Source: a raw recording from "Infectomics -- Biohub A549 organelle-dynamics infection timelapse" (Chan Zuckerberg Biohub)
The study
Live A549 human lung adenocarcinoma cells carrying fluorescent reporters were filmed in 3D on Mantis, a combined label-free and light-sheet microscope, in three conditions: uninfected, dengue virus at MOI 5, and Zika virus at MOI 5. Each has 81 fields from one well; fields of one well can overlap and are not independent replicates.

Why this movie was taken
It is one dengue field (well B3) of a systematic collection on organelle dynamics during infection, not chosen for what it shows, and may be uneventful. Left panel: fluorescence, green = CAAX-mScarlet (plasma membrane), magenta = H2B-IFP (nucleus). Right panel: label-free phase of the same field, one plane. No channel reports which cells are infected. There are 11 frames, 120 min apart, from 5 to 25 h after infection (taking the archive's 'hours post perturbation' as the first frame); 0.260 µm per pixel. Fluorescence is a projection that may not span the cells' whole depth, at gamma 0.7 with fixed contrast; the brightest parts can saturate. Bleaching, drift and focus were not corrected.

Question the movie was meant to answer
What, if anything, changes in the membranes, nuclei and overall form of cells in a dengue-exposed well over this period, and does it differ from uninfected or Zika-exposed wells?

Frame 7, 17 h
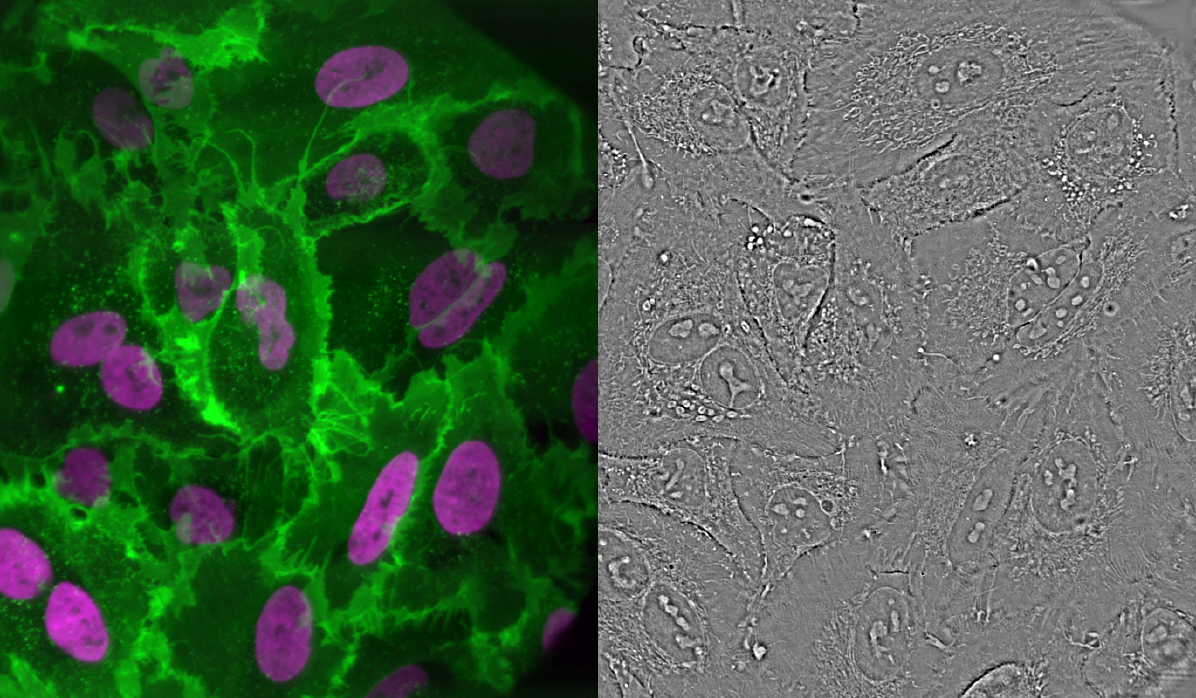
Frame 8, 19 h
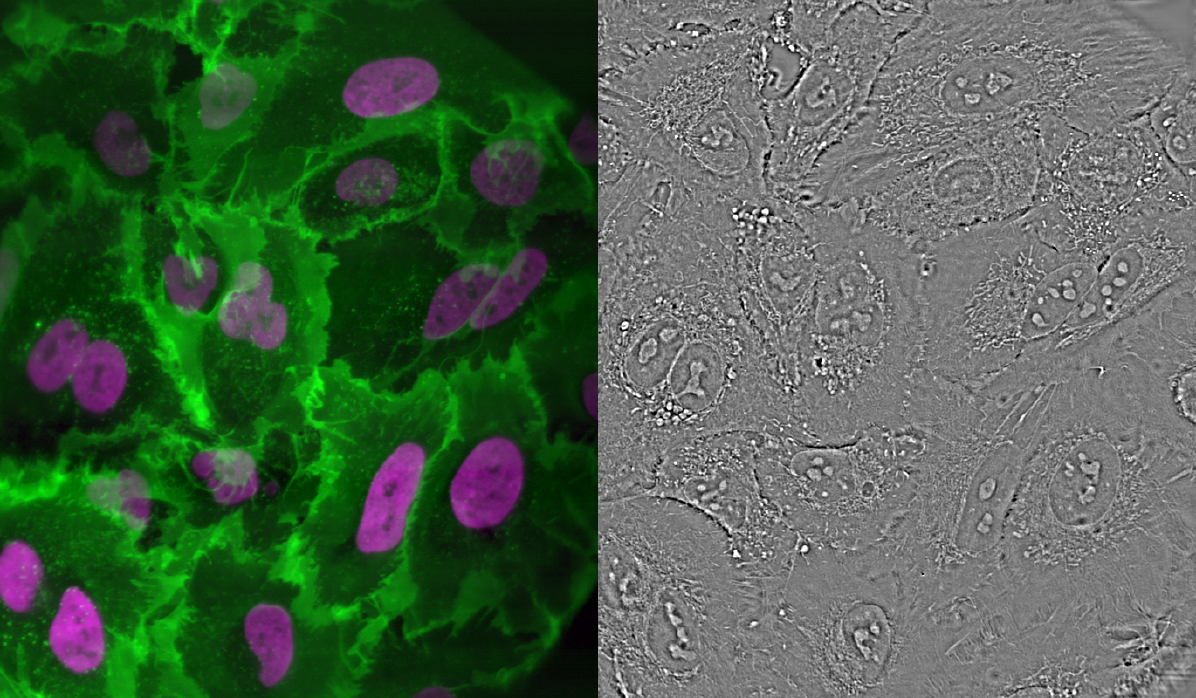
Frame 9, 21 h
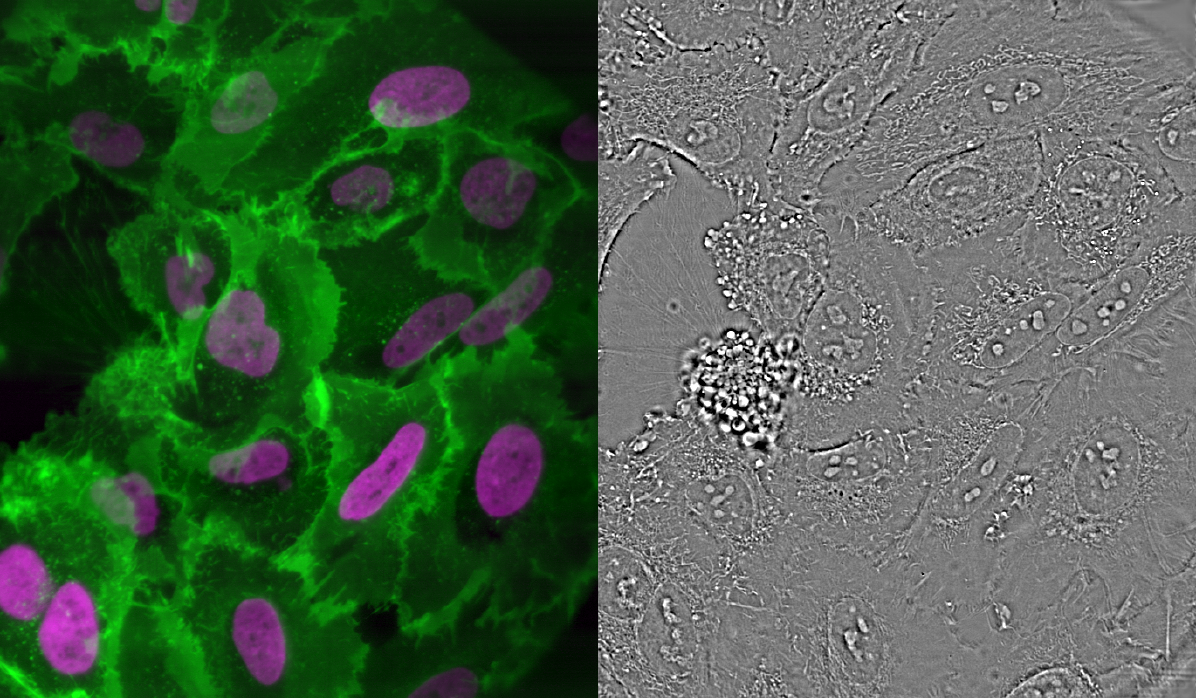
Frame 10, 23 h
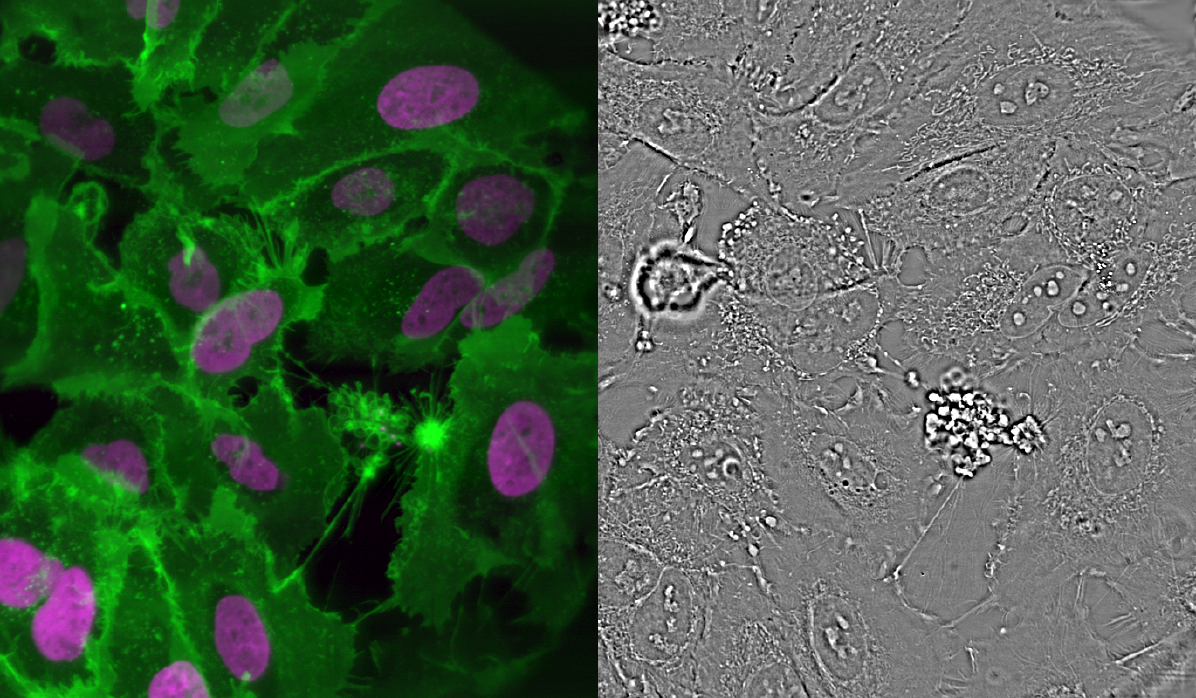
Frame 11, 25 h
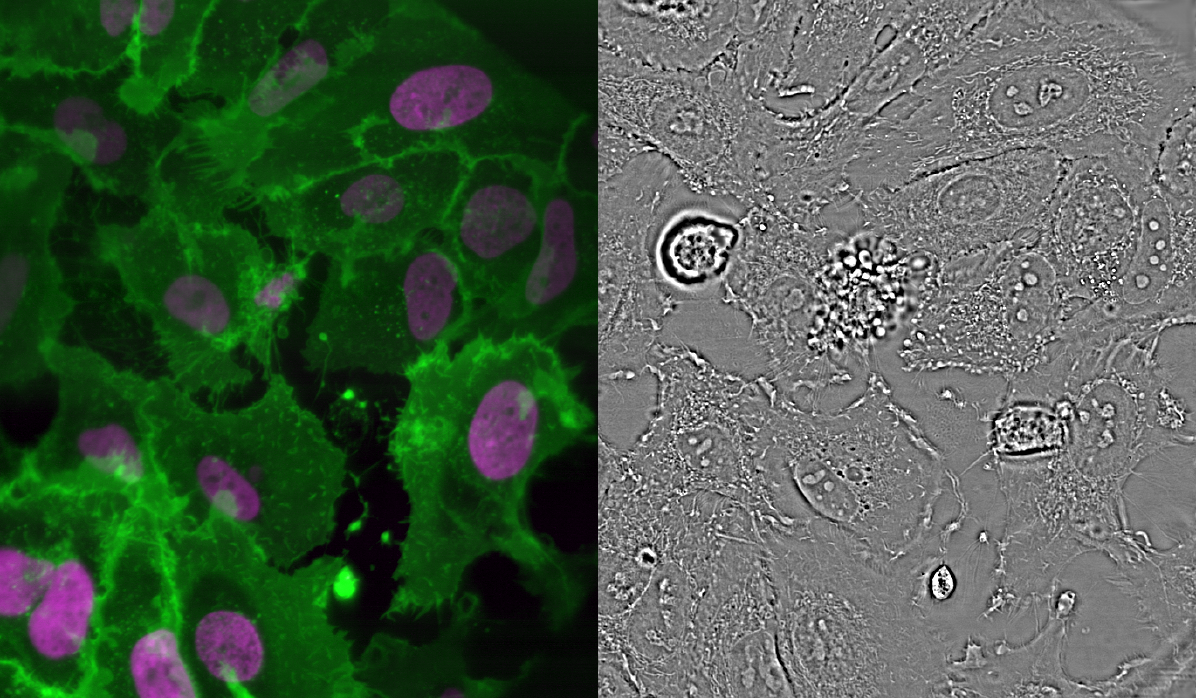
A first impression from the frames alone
Deaths start abruptly after 19 h and come one per interval in a single neighbourhood. In the frames, three spread cells turn into blebbing or fragmented heaps at 21, 23 and 25 h, while cells toward the periphery stay flat. The lobed-nucleus cell lay beside the first heap and near the second before it collapsed. Clustered timing could come from synchronous infection reaching a late stage, from signals or lost adhesion spreading from dying cells, or from a shared local stress. Neighbours of apoptotic cells are often protected by survival signalling in other epithelia, so a cluster would be informative. Three events in one field cannot show clustering statistically.

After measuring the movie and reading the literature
Late deaths in dengue wells, clustering unproven
In this dengue-exposed field 3 of 17 spread lung cells die, one per two-hour frame at 21, 23 and 25 h; similar late deaths appear in all three other virus-exposed fields opened and not clearly in the two uninfected ones, but there are too few to say whether one death makes nearby cells die.

What would settle this is missing: no channel marks infection or caspase activity, there is one well per condition, and only a few fields could be opened. Cause and mechanism are therefore inferred.

What is seen is death. Of 17 cells present at 19 h, 3 collapse: a binucleate cell by 21 h, a cell with a slanted nucleus by 23 h, and a lobed-nucleus cell by 25 h. The phase panel has no heap from 9 to 19 h. The slanted nucleus breaks into bright specks (4127 to 132 px) and the lobed one shrinks to a compact mass (5985 to 881 px); the binucleate cell's signal vanishes. The fluorescence projection may miss raised material, so that last loss alone would not prove nuclear destruction; the phase heap and the gap left behind support death. Frames two hours apart hide the order of steps, so 'abrupt' means within two hours.

Late heaps recur in both other dengue fields and in the Zika field, but not in two uninfected fields. The contrast is not perfectly clean: one uninfected field has rounded cells, including one with a small nucleus at 25 h, and the other a granular cluster at its edge. One dengue field starts dying at 17-19 h, so onset after 19 h is not general.

The single neighbourhood is unproven. A fourth heap sits at the top-left edge, over 90 µm away. Living cells lie between the victims: 5 of the 6 nearer to heap 1 than the slanted cell were intact at 25 h. Three cells drawn at random are as tightly grouped in 23-28% of draws. Yet the lobed cell was the nearest of all to heap 1, and when I used each heap's position at death, five successive deaths in three dengue fields leaned toward earlier ones (p=0.056); counting moved and edge heaps gave p=0.15, and 19 h positions p=0.16. This neither shows nor excludes weak spread. Strict nearest-neighbour spread is excluded. Neighbours infected together would look the same.

The simplest account is the known late cytopathic effect. Dengue at MOI 5 kills a minority of A549 cells (PMC3817122), and Zika-infected A549 cells begin rounding near 24 h (PMC9431523). The record has no paper and reports none of this. What remains new is only the timing and place of a handful of deaths.

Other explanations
1. Local spread from dying cells by signal, contact or lost adhesion: about 18%. For: lobed cell next to heap 1; two close successions in other fields; pooled p=0.056 using heap positions at death. Against: p=0.15 when the moved and edge heaps are counted; p=0.16 with 19 h positions; the lobed cell, nearest to heap 1, was not the next to die; 5 of 6 nearer cells outlived the slanted cell. Only strict nearest-neighbour spread is excluded.
2. Clustered infection (neighbouring cells infected together, then dying on their own clocks): gives the same pattern; included in the best explanation, not separable without an infection channel.
3. Well or imaging stress rather than virus: about 12%. For: one well per condition. Against: 0 of 2 uninfected fields with heaps under the same imaging.
4. Survival signalling protecting neighbours: about 3%. Most cells survive anyway, so survival beside a heap is not informative.
5. Division or floating debris mistaken for death: about 2% for these three; it explains some rounded objects elsewhere (Zika double body at 23 h followed by two spread cells; probably the uninfected pair at 17 h).

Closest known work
Nearest: PMC3817122 (opened), dengue in A549; the text reports 4.1% death at MOI 0.5 and 16.2% at MOI 5 by sub-G1, and measures caspases, annexin V and TUNEL. Same: virus named, cell line, MOI 5. Differs: population endpoints, no single-cell timing or position.
PMC9431523 (opened), Zika in A549: impedance falls from about 24 h as cells round. Same: cell line and onset window. Differs: Zika, population signal.
PMC7349056 (opened), Zika in A549: RIG-I restrains apoptosis; wild-type confluency unaffected at MOI 0.1 over 6 days. A caution, at low dose.
PMC9640912 (opened), live dengue imaging in U2OS: reporter from about 8 h, half maximum about 14 h; no death map in passages read.
PMC8590049 (opened): FGF2 from stressed cells protects others; no virus.
PMC4578671 (opened): method for spatial effects in time-lapse.
PMC5156923, PMC11308913 (not opened, abstracts): bystander death in hepatitis C; apoptosis-induced ERK waves.
Left as new: only per-cell timing and positions of a handful of deaths, too few for a finding.

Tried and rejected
Heap detector at thresholds 60 and 75: at 75 it misses two remnants and the edge heap, at 60 it also marks rounded live cells, lamellae and vacuolated cells, so events were checked by eye. First relabelling tests used 19 h positions and suggested no closeness; repeating with time-matched positions moved the pooled result to p=0.056 or 0.15, so I withdrew the claim that clustering is refuted. The power check passes only for strict nearest-neighbour spread. Other-field coordinates were read by hand. Bleaching, repeated frames and mitosis rejected for the three deaths. One uninfected and two dengue movies unopened (limit of five).

